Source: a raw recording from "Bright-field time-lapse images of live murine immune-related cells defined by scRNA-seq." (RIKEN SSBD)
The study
Single live mouse cells were filmed in bright field, then isolated by an automated cell picker and profiled by single-cell RNA sequencing, which gave each cell its type. One set covers three cell lines (T cell, leukemia, hematopoietic progenitor), the other primary blood cells (CD4+ T, CD8+ T and B cells).

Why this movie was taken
It is one of many recordings pairing a cell's label-free images with its sequencing-defined type; it was not chosen for a particular event. This cell was typed as the T cell line; the three lines were probably imaged as a mixture (inferred from the file name). Nikon Ti2-E, 20x objective, one focal plane, 30 frames, 1 min apart, 0 to 29 min. Grey levels are optical contrast and depend on focus; there is no fluorescent marker. The field is a 32 x 32 µm crop, enlarged 4x from 100 x 100 pixels (0.08 µm per pixel as shown), so fine detail is limited. The crop appears re-centred on the cell in each frame, so travel across the dish cannot be read. No treatment is recorded; medium, temperature and substrate are unknown.

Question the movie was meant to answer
What do the outline, size and internal texture of a single live cell of this type look like in bright field, and do they change over 29 min?

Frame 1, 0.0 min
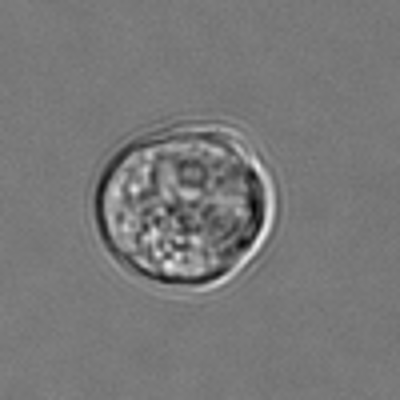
The system is one cell of a mouse T cell line, filmed without labels. Such lines proliferate continuously, and their cells are usually larger than resting T cells, with a big nucleus, prominent nucleoli and a shell of cytoplasm packed with mitochondria and vesicles. Cortical actomyosin under the membrane sets the cell's shape: even tension keeps it round, while local weakening or actin growth lets the edge bulge or crawl. Contrast here comes from differences in refractive index and focus, and the later RNA profile supplies the identity. The movie asks how stable this cell's outline, size and interior are over 29 min.

At the start the cell is intact and rounded, about 14 by 13 µm, well above the roughly 6-7 µm typical of resting mouse T cells and consistent with a growing line. Its cortex holds a smooth, slightly oval outline, with a low shoulder on one flank that could be a shallow bulge or early ruffle. No long protrusion or cleavage furrow is visible. Fine granules, probably vesicles, mitochondria or lipid droplets, crowd one side of the cell. Opposite them sits a ring about 2 µm across, perhaps a vacuole or a nucleolus; no nuclear boundary is clear enough to decide. The sharp edge and textured interior suggest a living cell, but one frame cannot prove it.

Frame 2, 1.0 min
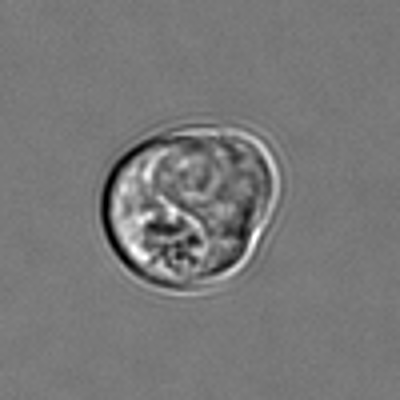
The cell reshapes its surface within a minute while keeping its overall size, about 14 by 13 µm. The low shoulder has become a broad, rounded lobe, and a shallow notch now separates it from the flank below. Cortical tension is therefore probably uneven: a weaker patch of cortex may be yielding to internal pressure, as in a bleb, or actin growth may be pushing the edge outward. The lobe's blunt outline doesn't settle which.

Inside, a smooth curved border now divides the granule-packed cytoplasm from a finer-textured body that contains the ring. This border is probably the nuclear envelope, with the organelles gathered beside it, perhaps around the centrosome. That reading makes the ring more likely a nucleolus than a vacuole, contrary to the earlier even split. The granules look coarser and more clustered, but cell rotation or a focus shift could explain that, and could also have brought the border into view, without organelles moving.

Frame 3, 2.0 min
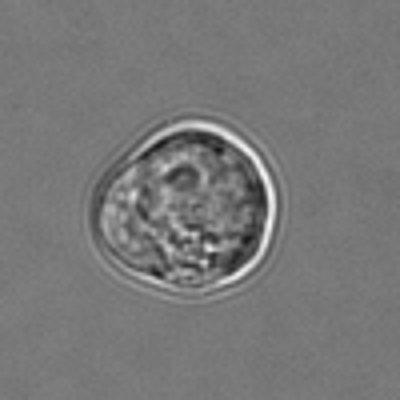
The cell has redistributed its surface again: the lobe and notch on one flank have smoothed into an even curve, while the opposite flank now bulges as a broad, blunt lobe with flatter sides. Its size is little changed, about 15 by 14 µm, so this looks like a fixed volume shifting under an uneven cortex. Actomyosin probably tightened where the notch closed and yields, or actin pushes, on the other side. Textured cytoplasm reaches into the new lobe, which argues against a fresh bleb, since these usually start clear of organelles.

The ring persists as a dark crescent in the finer-textured region, still fitting a nucleolus in a large nucleus. Granules remain clustered beside that region but look less coarse, and the curved border is no longer distinct, so calling it the nuclear envelope stays tentative. The rim contrast also changed on the bulging side, so a tilt or focus shift may explain part of the interior change.

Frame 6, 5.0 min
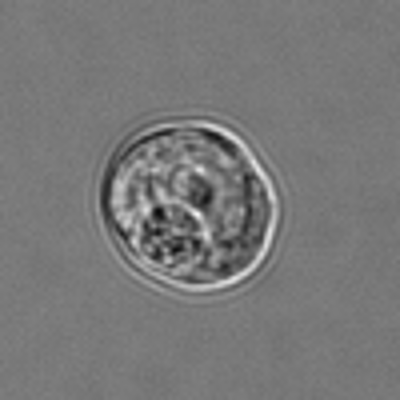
The cell keeps moving its weak or protruding patch of surface around without growing, staying about 14 by 13.5 µm. The broad lobe was drawn back within about a minute while the far shoulder swelled. That swelling then flattened, and by 5 min a low bulge occupies the neighbouring flank. A smooth, granule-poor crescent lies beneath the edge in the later bulges, which makes local cortical yielding, as in a bleb, more plausible than it was for the earlier lobe. Actin-driven protrusion or cell rotation remains possible.

Inside, the granules now form a compact mass about 6 µm across, with a sharp arc facing the finer-textured body. The arc's return after fading supports a real boundary passing through focus, probably an indented nuclear envelope around organelles gathered near the centrosome. A large vacuole or engulfed body could look similar. The putative nucleolus, now a darker spot beside the arc, has changed position and orientation, probably because the cell or nucleus turned, although focus may contribute.

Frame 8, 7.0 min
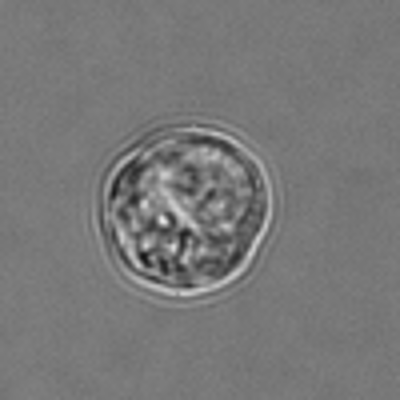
The cell keeps deforming its surface at nearly constant size (about 13 to 14 µm), and its internal boundary bends too. A blunt bulge rose beside the finer-textured body at 6 min and was drawn back by 7 min, leaving a shallow dip next to it. The neighbouring flank first sharpened into a corner, then flattened. Cortical tension is probably still shifting from patch to patch within a minute.

The border against the granules went from an arc to an S-curve to a nearly straight line. This fits a pliable nuclear envelope better than the round vacuole or engulfed body considered earlier, though a different slice of a folded nucleus could look the same. The putative nucleolus was a dark ring at 6 min, and two or more fainter spots lie there at 7 min, perhaps several nucleoli at another depth. Coarser granules also suggest a focus or tilt change.

The granule-poor crescent remains under the flank as its outline changes, so it may be thin cytoplasm around the nucleus, weakening my earlier bleb reading.

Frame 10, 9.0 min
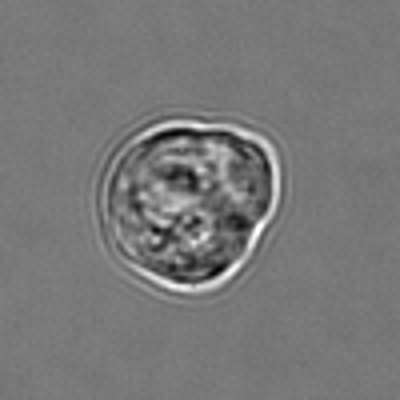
The cell now deforms more strongly, pushing out a broad lobe between two inward-pulled patches of surface, while its size stays near 14 µm. At 8 min one flank flattened and met its neighbour at a blunt corner over a granule-poor wedge. By 9 min the edge had turned inward close to that corner, and a shallower dip had formed at the lobe's other side. Local actomyosin contraction probably draws these patches in and displaces cytoplasm into the lobe, though actin-driven protrusion beside a passive crease could look similar. Textured material reaches well into the lobe, arguing against a fresh, organelle-free bleb.

The putative nucleolus is a clear single ring at 8 min and a dark arch at 9 min. Its recurrence supports one lasting structure and makes the several nucleoli I suggested at 7 min less necessary. It also argues against mitosis, when nucleoli usually disassemble, so the notch is unlikely to be a cleavage furrow. The straight border is lost, and the granules have swung by roughly 30° around the putative nucleolus since 8 min. The nucleus and its organelles may be starting to turn together, although the thicker rim means that a new focal slice could contribute.

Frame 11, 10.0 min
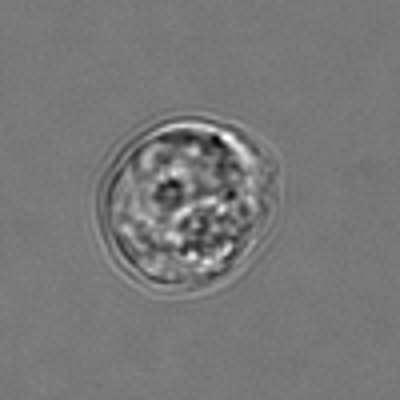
The cell turns its nucleus and organelles while its surface smooths: the sharp notch and the shallow dip beside the lobe have both largely filled within a minute. The notch therefore behaves like a transient cortical fold rather than a progressing furrow, probably as local actomyosin tension relaxed or evened out.

The lobe is not clearly withdrawn. A faint, granule-poor margin about 1.5-2 µm wide remains beyond a bright arc on that flank. The cell may have pulled its dense cytoplasm back and left a thin skirt or bleb, though a lobe tilted out of focus could look the same. The main body spans about 12-13 µm, or about 14 µm with this margin, so net volume loss is not evident.

The putative nucleolus is again a clear ring, and a curved border again caps a granule mass about 6 µm across. That layout matches 5-7 min, but its direction does not: the border lies some 65° from where it lay at 7 min, and the granules have swung round to another side of the nucleolus. The same structures in a new orientation suggest a real turn of about 20° per minute, carried by a lasting nucleus indented by clustered organelles. The whole cell may have rolled, or its contents may have turned inside the cortex.

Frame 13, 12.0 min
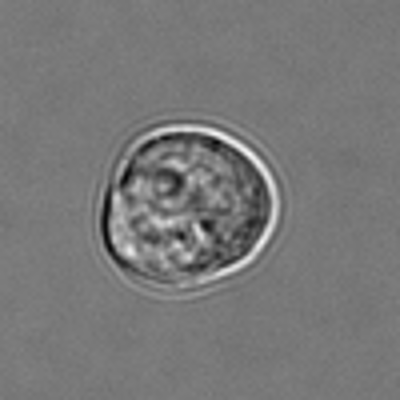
The cell keeps its lobe on the flank where the faint margin lay, then reshapes it into a broader blunt end. At 11 min finely textured cytoplasm fills this lobe, with an inward dip on one side and a nearly straight edge on the other. By 12 min the dip has filled out, leaving an egg-shaped cell about 14 by 12.5-13 µm, so there is still no clear growth. The 10 min margin was therefore probably this lobe out of focus or briefly cleared of dense cytoplasm.

Counted from its first clear appearance at 9 min, the bulge has lasted about three minutes and outlives most earlier ones. This hints at brief polarity, perhaps sustained by actin growth or by a cortex that stays weaker there. A small step on the opposite flank could be local contraction or a fold.

The putative nucleolus blurs out at 11 min and returns as a ring beside coarse granules, whose sharp border does not return. Because the rim contrast also shifts, focus or tilt explains this better than the structure dissolving and reforming.

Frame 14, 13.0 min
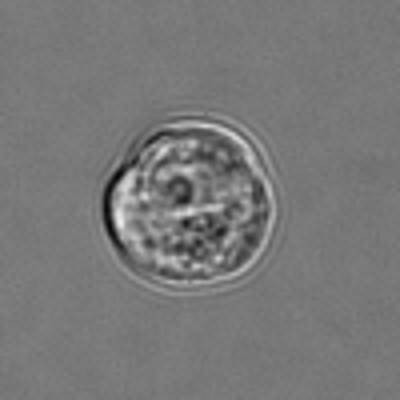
The cell draws in its blunt end and becomes rounder, about 14 by 13 µm, so its volume still seems to shift around rather than grow. The small step opposite has deepened into a shallow dip, beside a rounded bulge with a smooth, granule-poor margin. Cortical tension probably rose around the withdrawn lobe and at this dip, pressing fluid cytoplasm into the bulge, though actin growth could also push it out. A fainter dip lies on the far flank. Two facing dips might suggest an early furrow, but the persisting putative nucleolus makes division unlikely.

The straight border between nucleolus and granules is back, about 4 µm long, so its loss at 12 min was probably optical. It lies within about 15° of its direction at 10 min but more than 50° from that at 7 min, so the nucleus and organelles have kept most of their earlier turn. A curved line now also skirts the nucleolus on the side away from the granules. Together they may mark two sides of a flattened or indented nucleus, although a membrane fold or focus effect could produce the curve. The finer granules and thinner rim again indicate a changed focus or tilt.

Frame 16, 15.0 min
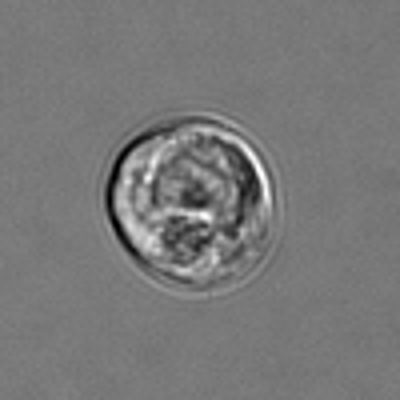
The cell evens out its cortical tension again. By 14 min the deep dip and its facing dip have filled, leaving an egg shape about 14 by 12.5 µm, and by 15 min it is nearly round at about 14 by 13.5 µm. The dips' disappearance argues further against a cleavage furrow and fits local contraction that relaxes within a minute or two. Beside the granules, a pale, weak-edged margin remains on one flank at 15 min. It may be thin cytoplasm or a shallow bleb, though tilt could produce it.

The finer-textured body blurs at 14 min, then shows its clearest outline yet. Curved lines on two sides and the bright border facing the granules nearly enclose a region about 7 µm across, with the putative nucleolus as a dark patch inside. The line I treated as ambiguous at 13 min is therefore more likely nuclear envelope, although a large vacuole or engulfed body isn't excluded. The granules look compact again, about 4 µm across, probably organelles clustered in a nuclear indentation; rotation or focus may explain the apparent tightening.

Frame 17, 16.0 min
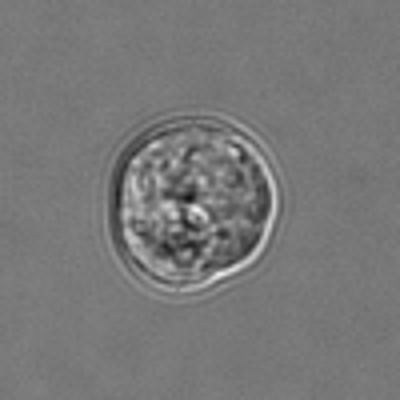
The cell pulls in a shallow patch of cortex beside the flank that had a pale, weak-edged margin, while its size holds at about 14.5 by 13.5 µm. That flank now has a crisp edge with textured cytoplasm reaching close to it. A shallow bleb may have refilled and firmed as cortical actomyosin reassembled, or the flank may simply have tilted into focus. The dip at its end probably reflects local contraction, like the earlier ones that relaxed within a minute or two.

The nearly closed nuclear outline and straight border are gone, although a dark spot remains close to the putative nucleolus's position. An envelope breaking down would be one explanation, but the greyer rim and this border's repeated returns favour a focus or tilt change. Where the border's brightest end lay, a bright oval body about 2 µm long appears, possibly a vesicle or vacuole, or a piece of the folded border at another depth. The granules look coarser and less compact, which weakens the suggestion that organelles had tightened by 15 min.

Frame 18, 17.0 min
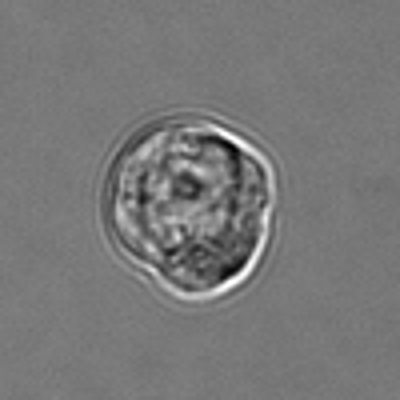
The cell relaxes one patch of cortex and tightens others: the 16 min dip fills into a firm convex edge, while a new dip forms across the granule-rich end and a shallower one on the adjoining flank. The putative nucleolus and granules keep nearly the same positions, so these are probably new sites of actomyosin contraction rather than the old dip carried round by rotation. Between them the granule-rich end bulges as a blunt lobe; overall size stays about 14.5 by 13.5 µm.

The putative nucleolus is again a ring about 2 µm across, inside a finer-textured body roughly 7-8 µm wide. A dark curved line bounds this body on one side, with granular cytoplasm beyond it, and a fainter line lies opposite. Their return supports an intact nucleus and weakens the envelope-breakdown alternative. The bright oval from 16 min is gone, so it was more likely a fold or vesicle passing through focus than a lasting vacuole.

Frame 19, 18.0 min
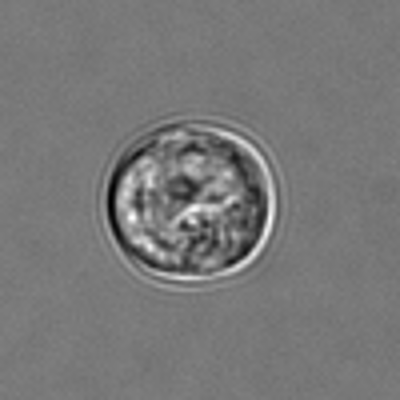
The cell evens out its cortical tension across the whole surface. Within a minute both dips fill and the blunt granule-rich lobe is drawn in, leaving the smoothest, most nearly circular outline so far, about 13.5 by 13 µm. The edge at that end now lies about 7 µm from the putative nucleolus instead of 9 µm, so the lobe shortened rather than just blurring. Actomyosin probably relaxed at the dips while tension or cortex repair pulled the lobe back. The smaller profile need not mean volume loss: the cell may have become taller, or a lobe may now point along the viewing axis.

The bright border returns as a gentle S-curve about 5-6 µm long between putative nucleolus and granules, and the dark line on the far side persists faintly. The border's return beside a nucleolus that barely moved favours a lasting indented nuclear envelope. The changed rim suggests that focus or tilt helped reveal it, so its bend need not be new.

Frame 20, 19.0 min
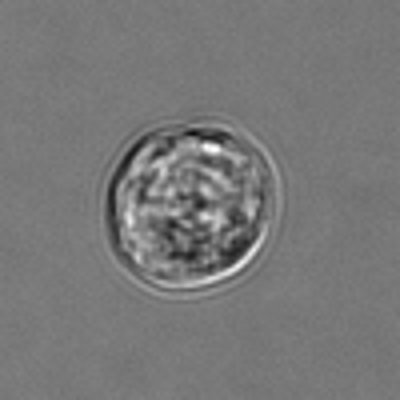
The cell loses the even surface tension of 18 min and lets one flank loosen, while its size stays near 14 by 13.5 µm. A faint-edged, granule-poor margin about 1-1.5 µm wide now runs along the flank on the nuclear side, and the firm bright edge ends where it begins. Because the neighbouring edge stays sharp, this is probably local: a shallow bleb lifting off weakened cortex, or a thin actin-driven skirt, as at 10 and 15 min. A tilt of that flank could look similar. At the margin's end the outline has a small step, with a shallow flattening beyond it that may be local contraction.

The putative nucleolar ring and S-shaped border are no longer recognisable; coarse granules and a new curved line replace them. A change of focal depth or a turn of the cell is likelier than nuclear breakdown, given their earlier returns. A bright body about 1.5 µm long under the step could be a vesicle or light focused by a membrane fold.

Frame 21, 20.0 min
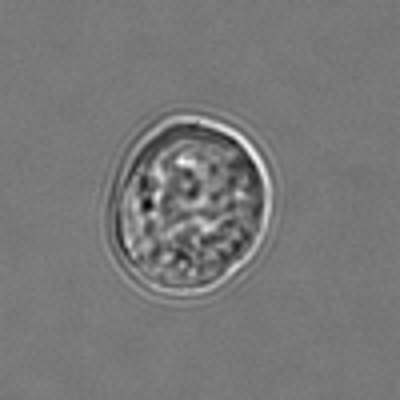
The cell firms up its loosened flank and becomes egg-shaped, about 14 by 12.5 µm instead of nearly round. A continuous sharp edge replaces the faint margin on the nuclear side, as expected if cortical actomyosin reassembled under a shallow bleb and pulled it in, although a flank tilting back into focus could contribute. The adjoining end now bulges over a smooth, granule-poor crescent about 1.5 µm deep, and the flank beside the granules flattens slightly. Fluid cytoplasm was probably squeezed toward the more yielding end, but thin cytoplasm around the nucleus would also look smooth.

The putative nucleolus returns as a dark, incomplete ring about 2 µm across in a finer-textured body roughly 6-7 µm wide. A curved line bounds this body beneath the crescent, and a wavy bright border separates it from the granules. Their return weakens nuclear breakdown as an explanation for 19 min and favours a lasting, indented nucleus. Smaller dark spots nearby could be extra nucleoli or condensed chromatin, or organelles above or below the nucleus.

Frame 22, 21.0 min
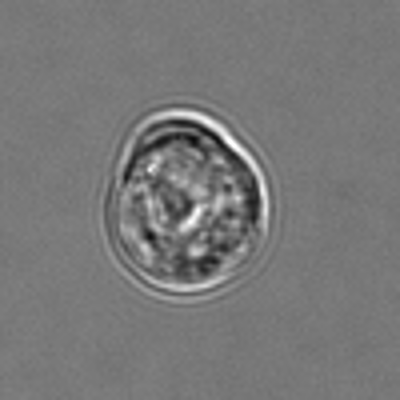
The cell turns the yielding end noted at 20 min into a distinct blunt lobe, set off by a shallow dip on one flank and a slight kink on the other. Its size stays about 14.5 by 12.5 µm, so cytoplasm is probably being displaced rather than volume gained. The lobe's outer zone is smooth and granule-free, with a thin arc running about 1-1.5 µm beneath the edge. In blebs of other cells, membrane lifts off and leaves the old cortex behind as such an arc, so this is the strongest bleb candidate so far. An actin-rich lobe, the nuclear envelope or an optical fringe could also give the arc.

The nucleolus is no longer a clear ring. A dark patch that is probably the same structure lies about 2 µm farther from this end, beside a bright bar about 2.5 µm long that may be a fragment of the wavy border. The nucleus may have shifted or turned as the lobe formed, although a focus change is equally possible.

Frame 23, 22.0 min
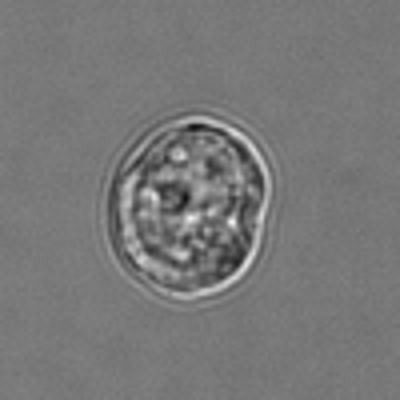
The cell draws in the smooth lobe and shifts its deformation to the next flank, with its overall size still about 14.5 by 13 µm. One side of the lobe has pulled nearly straight, and textured cytoplasm now reaches close to its edge where a clear zone lay a minute ago. This fits a bleb whose cortex reassembled and contracted, and its short life strengthens that reading, although an actin-driven lobe could also retract this quickly. The neighbouring flank now bulges over a smooth margin and ends in a new shallow dip, probably another patch of local actomyosin contraction. A curved line 1-2 µm beneath that flank could be the nuclear envelope, a membrane fold or a cortex left behind.

The putative nucleolus is again a dark ring about 2 µm across, within about 0.5 µm of the 21 min dark patch, supporting their identity as one structure. The bright bar has given way to separate spots, so it was more likely a border or fold crossing focus than a lasting organelle.

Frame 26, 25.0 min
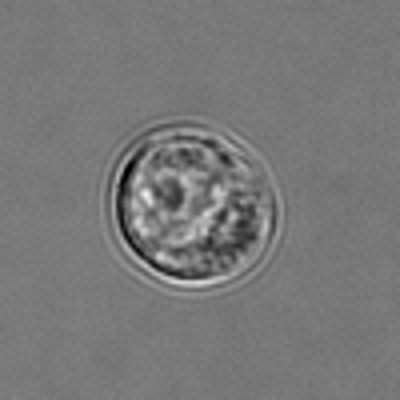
The cell makes one more strong deformation and then evens out its tension, ending nearly circular at about 13 by 13 µm. At 23 min the flank dip had filled, while a sharp notch indented the opposite flank and a blunt lobe stretched the cell to about 15 µm. That lobe lies at the end I described as drawn in at 22 min, so its withdrawal was incomplete or it re-extended. By 24 min notch and lobe had smoothed away, probably as contracting actomyosin relaxed at the notch and cortex pulled the lobe back. A small step and a faint, granule-poor margin remain beside the granules, perhaps a shallow bleb or a tilted flank. The slightly smaller profile, as at 18 min, could mean a taller cell rather than volume loss.

The putative nucleolus passes from a dark streak beside a bright bar to a crescent, then a dark oval of 2-2.5 µm. It again sits in a finer-textured body, with a bright border about 5 µm long facing the granules. Focus clearly changed, but this recurring layout supports an intact interphase nucleus.

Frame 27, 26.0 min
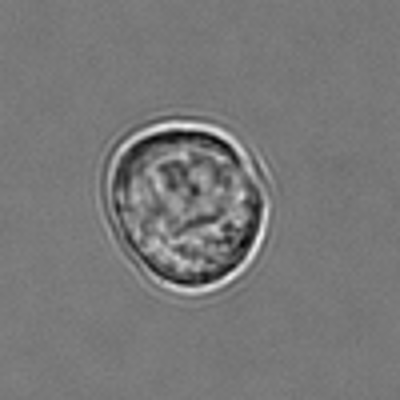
The cell firms up the loose flank beside its granules and draws it in. Where a step and a faint, granule-poor margin lay at 25 min, a crisp edge now runs almost straight into a slight dip and ends at a blunt corner. A shallow bleb whose cortex reassembled and contracted would do this, as would a tilted flank returning to focus; a faint line just outside the edge could be a remnant of the margin or an optical fringe. The opposite flank has also flattened, leaving the cell about 14 by 13 µm, so the smaller profile at 25 min did not mark lasting volume loss.

The bright border facing the granules gives way to a dark line about 3.5 µm long, slightly shifted and turned. Because the rim contrast changed too, this is probably the same indented nuclear envelope at another focus. A bright arc bounds the far side of the finer-textured body, about 5.5 µm away. The putative nucleolus breaks into a dark, arched patch and a small spot, more likely a new focal slice or a turn than disassembly.

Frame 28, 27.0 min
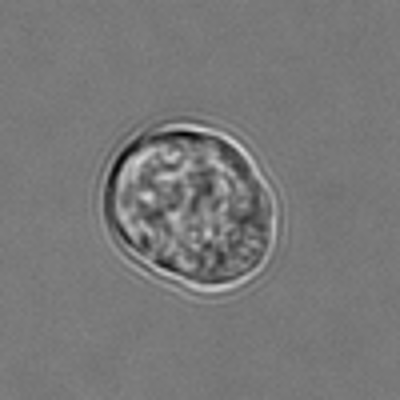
The cell tightens two facing patches of cortex and pushes the end between them, on the granule side, into a broad blunt lobe. The slight dip at 26 min now borders this lobe on one flank, and a new shallow dip borders it on the other, leaving the cell about 14.5 by 12.5 µm without clear growth. Local actomyosin contraction probably displaces cytoplasm into the lobe. Fine granules reach close to its edge, which argues against a fresh, organelle-free bleb, although actin-driven protrusion or a refilled bleb would fit.

The putative nucleolus and the dark line facing the granules are no longer recognisable; mottled texture with short dark streaks fills the middle. The rim is thinner than at 26 min, and the same layout has blurred out and returned several times before, so a new focal slice or a turn of the cell is a likelier cause than nuclear breakdown. The rim's one-sided shading points much the same way in nearly every earlier frame, so it probably comes from the illumination and does not itself show that the cell tilted. Without the nucleolus as a guide, this frame alone cannot exclude an early furrow, but the dips are shallow and similar pairs relaxed within one or two minutes.

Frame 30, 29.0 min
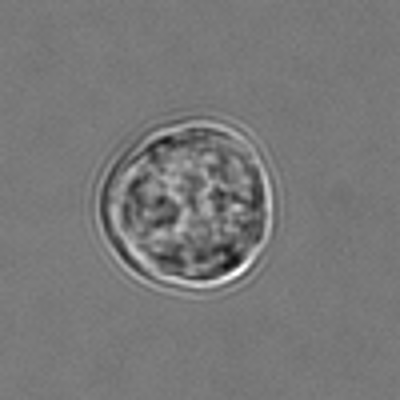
The cell relaxes the paired dips within a minute, becoming nearly round at about 13.5 by 13.5 µm by 28 min, then begins another mild deformation. The lobe between the dips is drawn in, as local actomyosin tension probably evens out. On the nuclear side, the weak-edged flank at 28 min becomes a firmer bulge over a smooth margin about 1-1.5 µm wide at 29 min, beside a shallow flattening. A bleb regaining its cortex or a flank tilting into focus would fit.

The putative nucleolus returns as a clear ring about 2 µm across at 28 min, facing a hooked bright border about 6 µm long; at 29 min it is a dark C-shaped patch and the border fades. This removes most of the 27 min doubt: the nucleus probably stayed intact, and those dips were not an early furrow. Over 29 min the outline and visible interior change minute by minute, without clear growth or division, though focus and rotation limit what the texture can tell us.

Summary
This mouse T-line cell holds its size while its surface keeps deforming and its interior turns. Actomyosin under the membrane probably contracts locally and displaces cytoplasm into more yielding or actin-driven patches. From 0 to 7 min, low lobes rise and flatten on different flanks. At 9 min a broad lobe stands between a sharp notch and a shallower dip; the notch largely smooths by 10 min, but a lobe stays on that side until about 12 min. Paired dips at 13 min fill by 14 min. The cell is nearly circular at 18 min, forms a clear-ended lobe at 21 min, is notched and stretched to about 15 µm at 23 min, and is round again at 25 min. Another pair of dips at 27 min relaxes by 28 min. Most deformations last one to three minutes. Inside, a probable nucleolus and a border facing clustered granules recur throughout, which suggests an intact, indented interphase nucleus. Between 7 and 10 min this layout turns by about 65°, and it does not return to its first direction. The cell neither divides nor grows clearly.

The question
The movie answers this partly. It answers clearly for the outline: the cell is rounded to egg-shaped and changes every minute, from a smooth oval (0 min) to notched (9 min), lobed (21 min) and nearly round (18, 25 and 28 min). Size is also fairly clear: the profile is mostly 12.5-15 µm across and its area varies by about 3%. Any decline is near 5%, small enough for focus to explain, and cell height, so volume, is unknown. The interior is answered only in part. Fine-textured and granular regions with a ring about 2 µm across recur (0, 8, 17 and 28 min), and their change of direction at 7-10 min is probably real. Other apparent changes are mixed with focus. One cell cannot show what is typical, but three other recordings of this line also show rounded cells with low bulges and dips, whereas a leukemia-line cell from the same set elongates and extends protrusions.

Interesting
1. Dips and lobes relax within minutes around a rounded cell. This could mean an unstable, contractile cortex, or a stress response. Three other cells of the line deform in similar ways, so it is not peculiar to this cell. I am confident of the shape changes but not of the cause. Testing: image labelled actin and myosin, and compare blebbistatin with Arp2/3 inhibition, alongside a viability dye.

2. The 21 min lobe has a granule-free zone with an arc 1-1.5 µm beneath its edge, and it is partly drawn in by 22 min. It may be a bleb leaving old cortex behind. Blebs of other cells expand in about 10-30 s and retract over 1-2 min (PMC4632591), so the timing fits but one frame a minute misses the expansion. Confidence is moderate to low, because nuclear envelope or an optical fringe could look alike. Testing: image membrane and actin labels together every second or so.

3. The border between probable nucleolus and granules turns by about 65° between 7 and 10 min, roughly 20° per minute, then swings by smaller amounts. The cell may roll, or its nucleus and organelles may turn inside it. Confidence is moderate that the visible layout turns, and low for which part moves. Testing: take z-stacks with DNA, nucleolar and centrosome markers, plus a surface bead to separate the two.

